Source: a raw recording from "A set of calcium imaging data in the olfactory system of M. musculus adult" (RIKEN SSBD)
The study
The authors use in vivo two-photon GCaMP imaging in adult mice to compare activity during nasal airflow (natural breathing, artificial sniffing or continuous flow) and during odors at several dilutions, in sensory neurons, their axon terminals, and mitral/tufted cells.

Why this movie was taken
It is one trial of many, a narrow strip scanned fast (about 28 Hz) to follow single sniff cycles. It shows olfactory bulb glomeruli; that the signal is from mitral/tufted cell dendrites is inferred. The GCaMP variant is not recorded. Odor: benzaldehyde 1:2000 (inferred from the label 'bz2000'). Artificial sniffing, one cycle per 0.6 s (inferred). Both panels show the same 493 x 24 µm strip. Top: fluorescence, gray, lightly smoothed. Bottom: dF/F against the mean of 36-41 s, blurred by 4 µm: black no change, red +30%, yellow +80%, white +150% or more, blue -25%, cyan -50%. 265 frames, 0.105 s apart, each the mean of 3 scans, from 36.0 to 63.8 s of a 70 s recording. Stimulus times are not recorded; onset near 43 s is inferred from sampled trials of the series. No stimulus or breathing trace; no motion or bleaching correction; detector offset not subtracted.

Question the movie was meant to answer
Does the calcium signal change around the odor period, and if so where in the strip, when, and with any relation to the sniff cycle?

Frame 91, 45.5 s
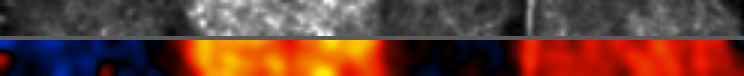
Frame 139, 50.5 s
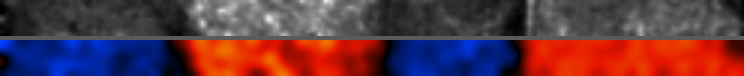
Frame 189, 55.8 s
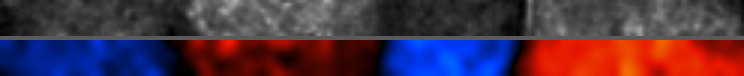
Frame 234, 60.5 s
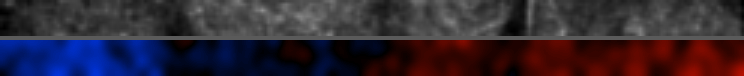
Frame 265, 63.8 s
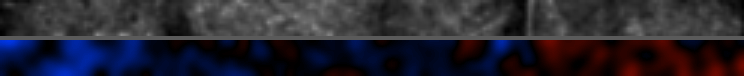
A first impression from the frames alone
Suppression begins when the odor response ends, skips sniffs, and lifts sniff by sniff over about 4 s. Seen: this glomerulus kept its 0.6 s pulses, slightly shifted down, through the whole odor period after one enlarged crest of about 24% at 43.7 s. When the wide glomerulus collapsed, it fell 20-26% below its mean with only faint pulses until about 57.3 s, then its crests climbed in steps. The tufts beyond the gap kept cycling, so a missed sniff cannot explain it. It is little changed during the odor yet marked at both transitions. Inference: offset-driven interneuron inhibition, reduced axonal release, or odor drive that masked a growing suppression until it was withdrawn. The last option would mean the near-normal odor-period rhythm was a balance of excitation and inhibition. Earlier notes report a far smaller dip in the airflow trial.

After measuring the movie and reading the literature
Glomerulus goes quiet when the odor ends
In one odor trial, one mouse olfactory bulb glomerulus kept pulsing with each sniff during a roughly 12-second odor response, but about 50 thousandths of a second earlier in the sniff; when the response ended it went almost silent for about 2 seconds and recovered over 3-4 seconds.

What cannot be tested comes first: there is one odor trial, no blank-valve trial, no varied odor duration and no flow or input recording. Repetition, duration dependence and mechanism are open.

The suppression itself is real, in one glomerulus of four response regions. Its sniff pulses ran through baseline and odor; the last odor crest came at 54.95 s, almost with that of the wide glomerulus (55.06 s). The next three cycles averaged -36, -48 and -47% against a baseline cycle SD of 2.4%, and pulse amplitude fell from 18 to 4-7. Seven of 14 post-odor cycles lie below every baseline cycle. Level and amplitude recovered together, crossing zero at 59.9 s and overshooting by 12-14%. Tufts beyond the gap kept cycling. The loss is uniform and confined to the glomerulus, and the bright edge beside it moved 0.2 original pixels. Averaging three scans attenuates the sniff rhythm by 5% and cannot create a 2 s local silence. Absolute percentages depend on display scaling.

The first reader's picture of slightly lowered but otherwise ordinary pulses needs correcting. Pulses moved earlier in the sniff in 18 of 18 odor cycles and later again in 12 of 12 post-odor cycles. Drift-corrected, the step is about -50 ms, against 0 +/-2 ms when only airflow rose. Exact return to baseline phase is not shown.

This fits masking: odor weakens airflow drive, supplies earlier drive of its own, then leaves the weakness exposed. One neighbour of three other regions lost its sniff pulses during odor and stayed suppressed for several seconds after. But masking is inferred. Adding a 12.8% rhythm to intact airflow pulses would give the same phase change. Recovery also mirrors decaying tuft activity (r = -0.94), as lateral inhibition predicts. Against simple tuft inhibition, tufts were at least as active during odor, without a dip, and in the airflow trial the glomerulus dipped while tufts were below baseline. That trial's dip (-14.6%, pulses kept) leaves room for a valve contribution. I put masking at 45% and bulbar inhibition at 35%.

Suppression after odor offset in mouse M/T glomeruli is published (PMC13066794). Odor-shifted, flow-invariant phase is, from memory, the likely source paper's main claim; that paper could not be opened. What remains, within the passages I read, is their combination in one glomerulus: a phase-shifted rhythm with little change in mean, then near-silence and graded recovery. Varying odor duration while imaging glutamate input, with a flow sensor and blank valve, would decide.

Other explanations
1. Bulbar inhibition, triggered by offset or outlasting the odor (about 35%). For: tufts stay +50% during the silence and decay as this glomerulus recovers, r = -0.94. Against: tufts were +55 to +71% during odor with this glomerulus at only -2 to -7%, so inhibition also needs masking by odor drive or a new offset trigger. In the airflow trial the tufts are below baseline while this glomerulus dips, r = -0.22.
2. Depression or afterhyperpolarisation from the glomerulus's own odor activity (about 15%). For: immediate, graded, overshooting. Against: mean calcium from 46 s was slightly below baseline.
3. Valve-related flow change as sole cause (about 4%); it may contribute, as the airflow dip is about 30% as deep. Against: pulses persist there, and tufts keep cycling in the odor trial.
4. Motion, focus, bleaching, frame loss or averaging (about 1%): local, reversible, no displacement.

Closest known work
Nearest opened: PMC13066794 (opened in part). Same: mouse M/T glomerular dendrites, suppression after odor offset, with adaptation and inhibition discussed. Differs: 5 s odors; passages read do not resolve sniff pulses. Left as new, within what I read: a phase-shifted sniff rhythm with nearly unchanged mean, followed by near-loss of pulses and graded recovery, in one glomerulus and one trial.
PMC8059884 (opened passages): suppressed M/T calcium nearly always accompanies suppressed glutamate input; supports loss of input in general, not tested at this offset.
PMC7378796 (opened passages): sniff locking and odor-evoked phase shift in putative mitral cells; no offset silence in passages read.
PMC6597857 (opened passages): artificial inhalation, inhalation-linked suppression, clean-air responses rare.
PMC8474650, PMC4585128 (keyword lookups returned no match): adaptation/habituation, otherwise unread.
PMC3578271 (abstract only): juxtaglomerular cells code odor offset.
PMC7335155 (abstract opening only): antagonism in sensory neurons.

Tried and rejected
Skipped sniff: rejected, tufts keep cycling. Motion: rejected; the apparent 33 px registration shift in a check occurs where the glomerulus is dark, while the bright edge moves 0.2 original px. Clock drift: cannot make the abrupt odor step; correcting for it reduced my estimate from 61 to about 50 ms. Absolute-phase counts in a check wrapped at 0.601 s and depended on period, and were replaced by a check. Averaging 3 scans: computed gain at the sniff period is 0.95 with 5.7 samples per cycle. My earlier dismissal of tuft-driven inhibition was too strong given r = -0.94. The sigmoid recovery fit was discarded: its lower asymptote lies below the measured dip.

